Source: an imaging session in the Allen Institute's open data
# A slow signal in twenty interneurons, and a surge when the flashes stop

In the visual cortex of this mouse, nine inhibitory neurons in ten became more active when the animal ran. Twenty cells near the surface followed something else. Scattered among ordinary neighbours, they rose and fell together over tens of seconds, and running, licking, reward and the picture on the screen explained little of it.

A second surprise came after the task was over. When an hour of flashing stripes ended, the superficial interneurons climbed within a second and a half to an average level they had never sustained during the task, while the mouse sat almost still. Both observations suggest that interneurons at the top of the cortex answer to more than running and the individual flash.

## The circuit and the experiment

Inhibitory interneurons control when and where the excitatory cells of the cortex can fire. Other work has sorted them into families. Parvalbumin cells inhibit cell bodies, and somatostatin cells inhibit dendrites. VIP cells mainly inhibit other interneurons. Neurogliaform cells and their relatives spread slow inhibition through layer 1, where feedback from other brain areas arrives. VIP and layer 1 cells are concentrated near the surface, and the first two families become commoner below.

Here the calcium indicator jGCaMP8s was expressed in inhibitory neurons of all families, so no cell's family is known. Eight planes in one 400 µm wide column of primary visual cortex were imaged about eleven times a second, yielding 515 cell bodies that stayed in view through a slow drift of focus. I call the 248 at depths of 20 to 156 µm the upper cells, and the 267 at 196 to 308 µm the deeper cells. Activity is given as the percentage by which a cell's fluorescence exceeds its baseline.

The mouse, a four-month-old female head-fixed on a running wheel, was at an early stage of learning to detect changes. A grating appeared for a quarter of a second every three quarters of a second, with grey in between. Occasionally it turned by 90 degrees, and a prompt lick earned water. Licking too early restarted the wait. This mouse was impatient and cut short 1,321 of 1,399 trials. As a result, only 69 of 4,801 flashes were changes, and the cortex typically saw the same grating 60 times in a row.

## Running opens the upper cells to a repeated grating

The mouse ran for a quarter of the hour. Running was accompanied by higher activity in 462 cells (90%) and lower activity in only 11. Mean activity went from 6% at rest to 26% on the move. This much is expected, since locomotion recruits VIP, somatostatin and parvalbumin cells alike during visual stimulation (Pakan and colleagues, eLife, 2016).

Running added about the same amount to the visual response of upper and deeper cells, but the two started from different places. In the resting mouse, a repeated flash raised the deeper cells by 3.5% and the upper cells by just 0.4%. During running the responses were 8.3% and 4.6%. The share of upper cells that reliably followed the flashes went from 19% to 67%, while the deeper share moved from 52% to 75%. The upper cells could still be reached at rest, because a changed grating raised them by 7%.

One explanation is that a much-repeated grating drives the upper cells too weakly to matter until arousal brings them closer to threshold. Part of the running response could be motor, however. The mouse braked in time with the flashes, from about 11 to 4.5 centimetres per second on average, so its movement shared the rhythm of the stimulus.

## Twenty cells follow a slow signal

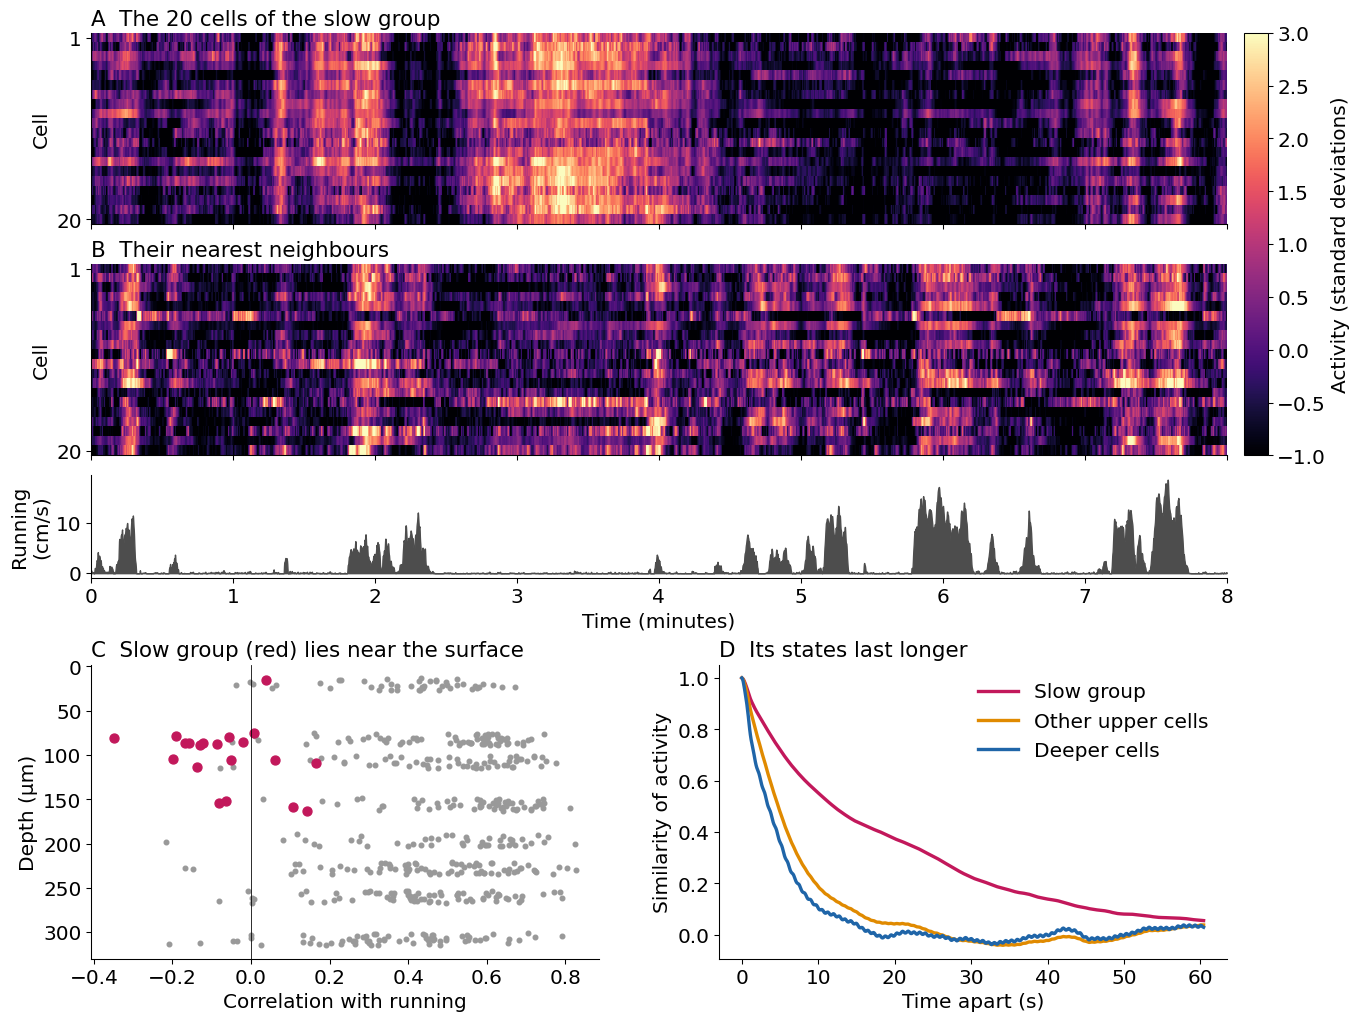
The figure shows eight minutes that include one of the group's strongest episodes. For more than a minute the twenty cells are active together while the mouse stands still and their neighbours are mostly quiet. During some later runs the pattern reverses, and during others both sets rise together.

The group made up 8% of the upper cells. One member lay at 20 µm, ten at 82 µm, five at 108 µm and four at 156 µm, and none lay deeper. Two members had an average correlation of 0.62, on a scale where 1 means identical fluctuations. Members more than 250 µm apart still correlated at 0.56, yet a member and its nearest outside neighbour, typically 21 µm away, reached only 0.15. The same twenty cells grouped together in each half of the session taken separately.

The group had no sharp edge. A looser fringe of about sixteen more cells partly followed it. Once running was allowed for, the average of the other upper cells echoed it too, with a correlation of about 0.5 and a fifth of the amplitude. The twenty therefore show in nearly pure form a fluctuation that running masks in their neighbours.

Their shared activity had a correlation of −0.08 with running, against 0.77 for the other upper cells. Running, licking, rewards and grating orientation together predicted 9% of its variation in held-out stretches of the session, against 69% for the other upper cells. The group was also slower. Its state persisted for about 21 seconds, the time over which its resemblance to itself fell to roughly a third. The rest of the population held a state for five or six seconds. The clearest link to behaviour was a weak tendency to be high during long spells with little running.

Movement of the brain is an unlikely source. Several members were visible in two adjacent planes, and their two images brightened together, whereas a shift in focus should brighten one and dim the other. Stray light from the surrounding mesh of axons and dendrites does not explain it either, because that mesh followed running. Nor was the mouse simply shutting its eyes: the deeper cells answered flashes equally well whether the group was high or low.

Such a group, spread across the field but concentrated in depth, probably shares an input, and may be a single cell type. Interneurons of one type are often electrically coupled, which would help hold them together. Bugeon and colleagues (Nature, 2022) found that fine molecular subtypes differ in how they follow brain state. A putative layer 1 type of VIP cell, and one subtype of neurogliaform cell, went against their relatives by preferring rest. Either is a candidate, but that is a guess, as is the idea that a slow neuromodulator drives the group. What these cells do to the circuit remains open. Their level gave almost no hint of whether the mouse would lick at the next flash.

## The upper cells surge when the flashes end

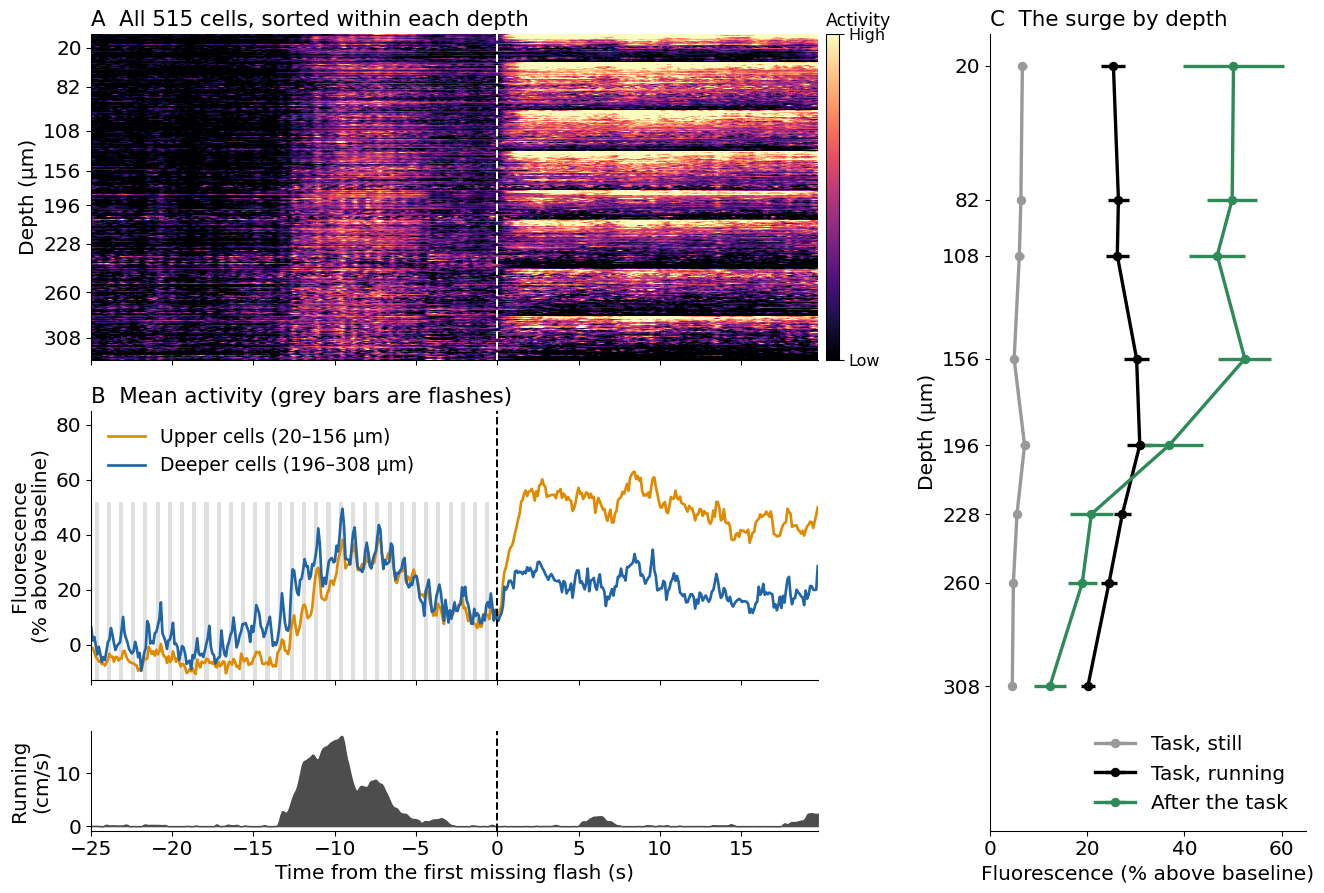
Imaging continued for twenty seconds after the last grating, with the screen presumably still grey. The upper cells began to climb as the next flash fell due. They were halfway up 0.6 seconds later and near their plateau by 1.4 seconds. They then averaged 50% above baseline, almost twice their running level of 27%, and were still at 44% when the recording ended. Their highest average over any equally long stretch of the task had been 38%. For 78 of the 248 upper cells, this was the most active such stretch of the whole session. The slow group joined in and averaged 62%.

The surge faded with depth. It averaged between 47% and 52% in each of the four upper planes, 37% at 196 µm and 12% at 308 µm. Running, by comparison, lifted every depth to between about 20% and 30%. In the shallowest plane a minority carried the surge: the typical cell there stood at only 12%, while about one in five more than doubled its fluorescence. Thirty-five cells fell clearly below their resting level when the flashes stopped. Of these, 32 were deeper cells, and they tended to be strong followers of the flashes.

The mouse licked a few times but barely turned the wheel, averaging 0.3 centimetres per second. It had been rewarded four seconds earlier, but the same period after its other rewards averaged only 11%. Slow drift of the focus cannot account for the surge, which appeared in cells that had been dimming over the hour as well as in those that had been brightening.

The surge happened once, but the start of the session offers a partial mirror image. Cells that rose most at the end also tended to be more active in the twenty seconds before the first grating than during the task (rank correlation 0.49, allowing for running). The flashing may therefore hold a particular set of cells down for as long as it continues.

Other work suggests a mechanism. VIP cells are suppressed by high-contrast gratings, with tuning complementary to that of somatostatin cells, and the two families inhibit each other (Millman and colleagues, eLife, 2020). In mice trained on this task with familiar photographs, VIP cells ramp up when one flash is left out (Garrett and colleagues, eLife, 2020). The deeper, flash-driven cells may thus restrain the upper cells until the flashes stop. If the surge is the same phenomenon as that ramp, it is already present at the grating stage of training, and it levels off into a plateau lasting many seconds.

Simple release is probably not the whole story. In the six still seconds before the task began, with no gratings yet shown, the upper cells stood at 17%, above their 6% at rest during the task but far short of the surge. Rebound from an hour of stimulation, or arousal at the broken rhythm, could supply the rest. No pupil measurement was available to separate these.

## A change nearly triples the response, but false licks carry no change signal

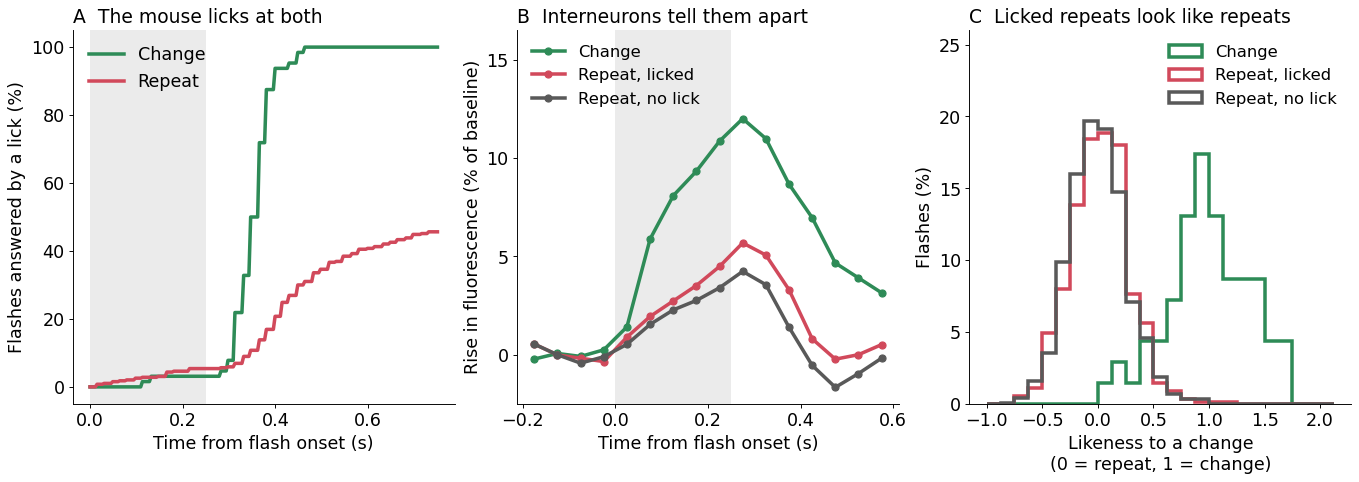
The mouse licked after all 64 changes for which it had to earn the water, typically at 0.35 seconds. It also licked after 46% of repeated flashes that followed a comparable three-second pause in licking, typically at 0.41 seconds. These errors were timed by the stimulus: 73% of all licking bouts began within the same third of the flash cycle. One might suppose that the cortex was often mistaking a repeat for a change.

The interneurons give little support to that idea. A change raised them by 8.5% during the flash, against 2.9% for the flash before it. The difference was clear by 50 to 100 milliseconds, well ahead of the tongue. The change response was significantly larger in 39% of cells and smaller in just one cell. By the third showing of the new grating the response was back to 2.8%, and it was no smaller after sixty or more repeats.

The pattern across cells identified 58 of the 69 changes on held-out trials. It looked like a change on only 10 of 890 repeats that drew a lick (1.1%), and on 13 of 1,280 that did not (1.0%). Licked repeats did evoke a slightly larger overall response, 3.1% against 2.5%, and those with the quickest licks reached 4.4%. That could reflect readiness or the start of movement, and it fell well short of a real change.

The change response probably arises because the inputs carrying the repeated orientation have adapted, while those carrying the new one are fresh. The false licks seem to originate elsewhere, in a readiness to treat any flash as worth a try. On this reading, what the mouse still had to learn was restraint. Excitatory cells were not recorded, though, and they could carry errors that the interneurons do not show.

Drinking brought no general excitation of the upper cells, which changed by only about 1% when the mouse had been at rest. Individual cells brightened or dimmed, but part of this was the brain moving as the mouse licked: cells visible in two planes brightened by 2% in one image and dimmed by 4% in the other. Most VIP cells across the cortex respond to reward early in learning an auditory task (Szadai and colleagues, eLife, 2022). Such a response in a minority of this mixed population could have been hidden by the movement.

## Many small preferences add up to an exact record of the grating

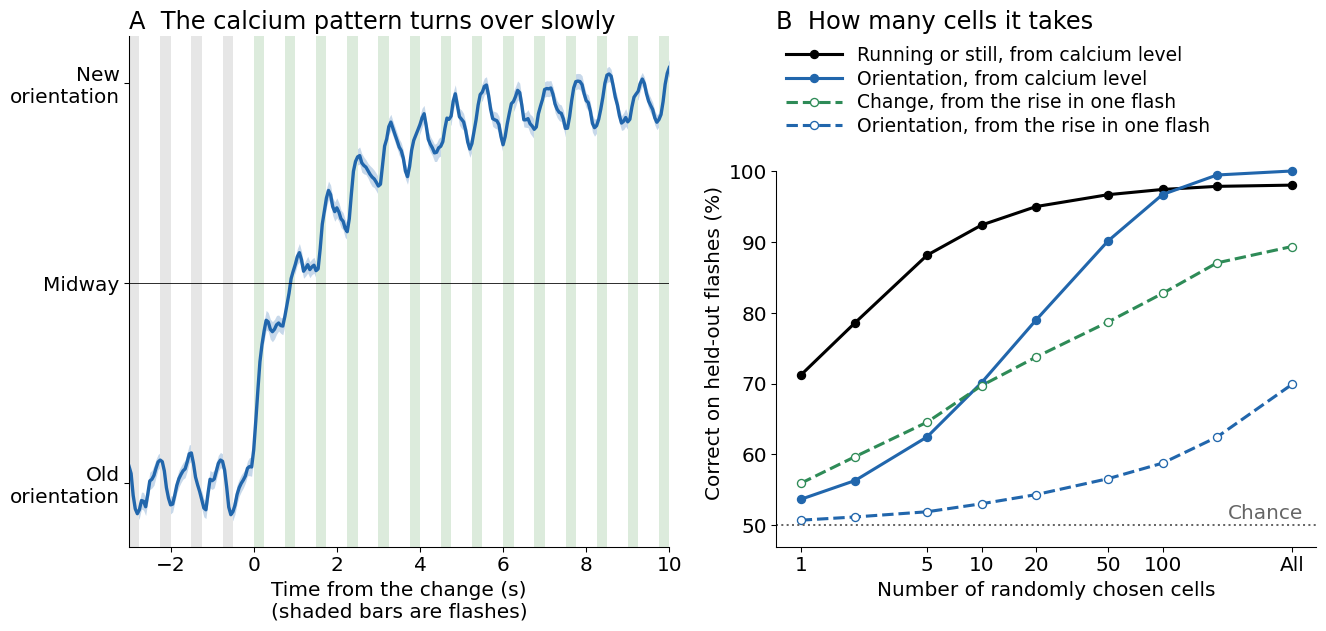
About a third of the cells (36%) were reliably more active for one orientation than the other, once running and drift were allowed for. The two preferences were nearly balanced, at 100 and 84 cells. The typical difference was modest, around 7% of baseline fluorescence. Together, however, the cells identified the orientation of every held-out flash from the ninth showing of a grating onward, whether the mouse was running or resting. The animal's running and licks alone gave 52%, close to chance.

The orientation was just as legible in the grey gaps between flashes. After a change, the pattern moved to its new state in steps, one per flash, with a time constant of 2.0 seconds (panel A). On the first flash of a new grating it still pointed to the old one 86% of the time.

This looks like the memory that the task requires, but much of it may be lingering calcium. The fresh rises in calcium, which lie closer to actual firing, pointed to the new orientation on 84% of first flashes, so news of the new grating arrives promptly. Yet they also gave the orientation in 88% of the grey gaps. Because a slow decay of calcium and a slow decay of firing look alike, the session neither establishes nor excludes that interneurons hold the previous image in sustained firing.

The cells also distinguished gratings of the same orientation. Each orientation came in two versions, half a turn apart, which should differ only in where the light and dark bars fall. The population told apart the two versions that I take to be horizontal on 99% of flashes, and the two vertical versions on 85%. The interneurons in this column thus probably retain information about the position of the bars, perhaps because each samples a slightly uneven set of position-sensitive inputs. Head-fixed mice move their eyes mainly sideways (Meyer and colleagues, Current Biology, 2020). That would shift vertical bars across the retina and leave horizontal ones in place, and is my guess at the reason for the difference.

## Running is legible in ten cells, the grating in fifty

The calcium levels of ten randomly chosen interneurons were enough to tell running from rest on 92% of flashes (panel B). The same number gave only 70% for the orientation of a much-repeated grating, which needed fifty cells to reach 90% and a hundred to reach 97%.

That accuracy draws on a signal built up over several flashes. The rise during a single flash said more about whether the grating had changed than about which grating it was. From that quarter of a second, a hundred cells told a change from a repeat 83% of the time, counting the two kinds of flash equally, but gave only 59% for orientation. The whole population gave 89% and 70%.

The gap between running and orientation follows from how the signals are distributed. Running pushes nearly every cell the same way, so any handful reports it. Orientation is spread over small differences of both signs, and emerges only when many cells are compared. An excitatory neuron that pooled nearby interneurons indiscriminately would therefore receive a strong signal about the animal's state and little about which grating was showing.

## Three cells at the extremes

One cell at 308 µm behaved almost like a metronome. It rose on 97% of repeated flashes, where the next most dependable cell managed 83%. It was also the best single detector of change. When the flashes stopped it dropped as much as 33% below its task baseline, though in so dim a cell that figure depends on how much surrounding glow is subtracted. Its strong, dependable drive by a large grating would suit a somatostatin or parvalbumin cell.

Two cells in the shallowest plane, in layer 1, did the opposite. They averaged only 5% and 7% through the task and hardly responded to repeated flashes. They had stood at 34% and 46% before the first grating, and they leapt to 127% and 183% after the last. Judged on the task alone they would have seemed nearly idle. They may be among the cells that the flashing suppresses most strongly.

These three cells mark the ends of a gradient that runs through this one column in one mouse. Deeper interneurons follow the stimulus flash by flash. Upper interneurons follow it mainly when the animal moves or the picture changes, and on average were most active once it had gone. Among them sits a small, tightly bound group whose driving signal this experiment did not measure.

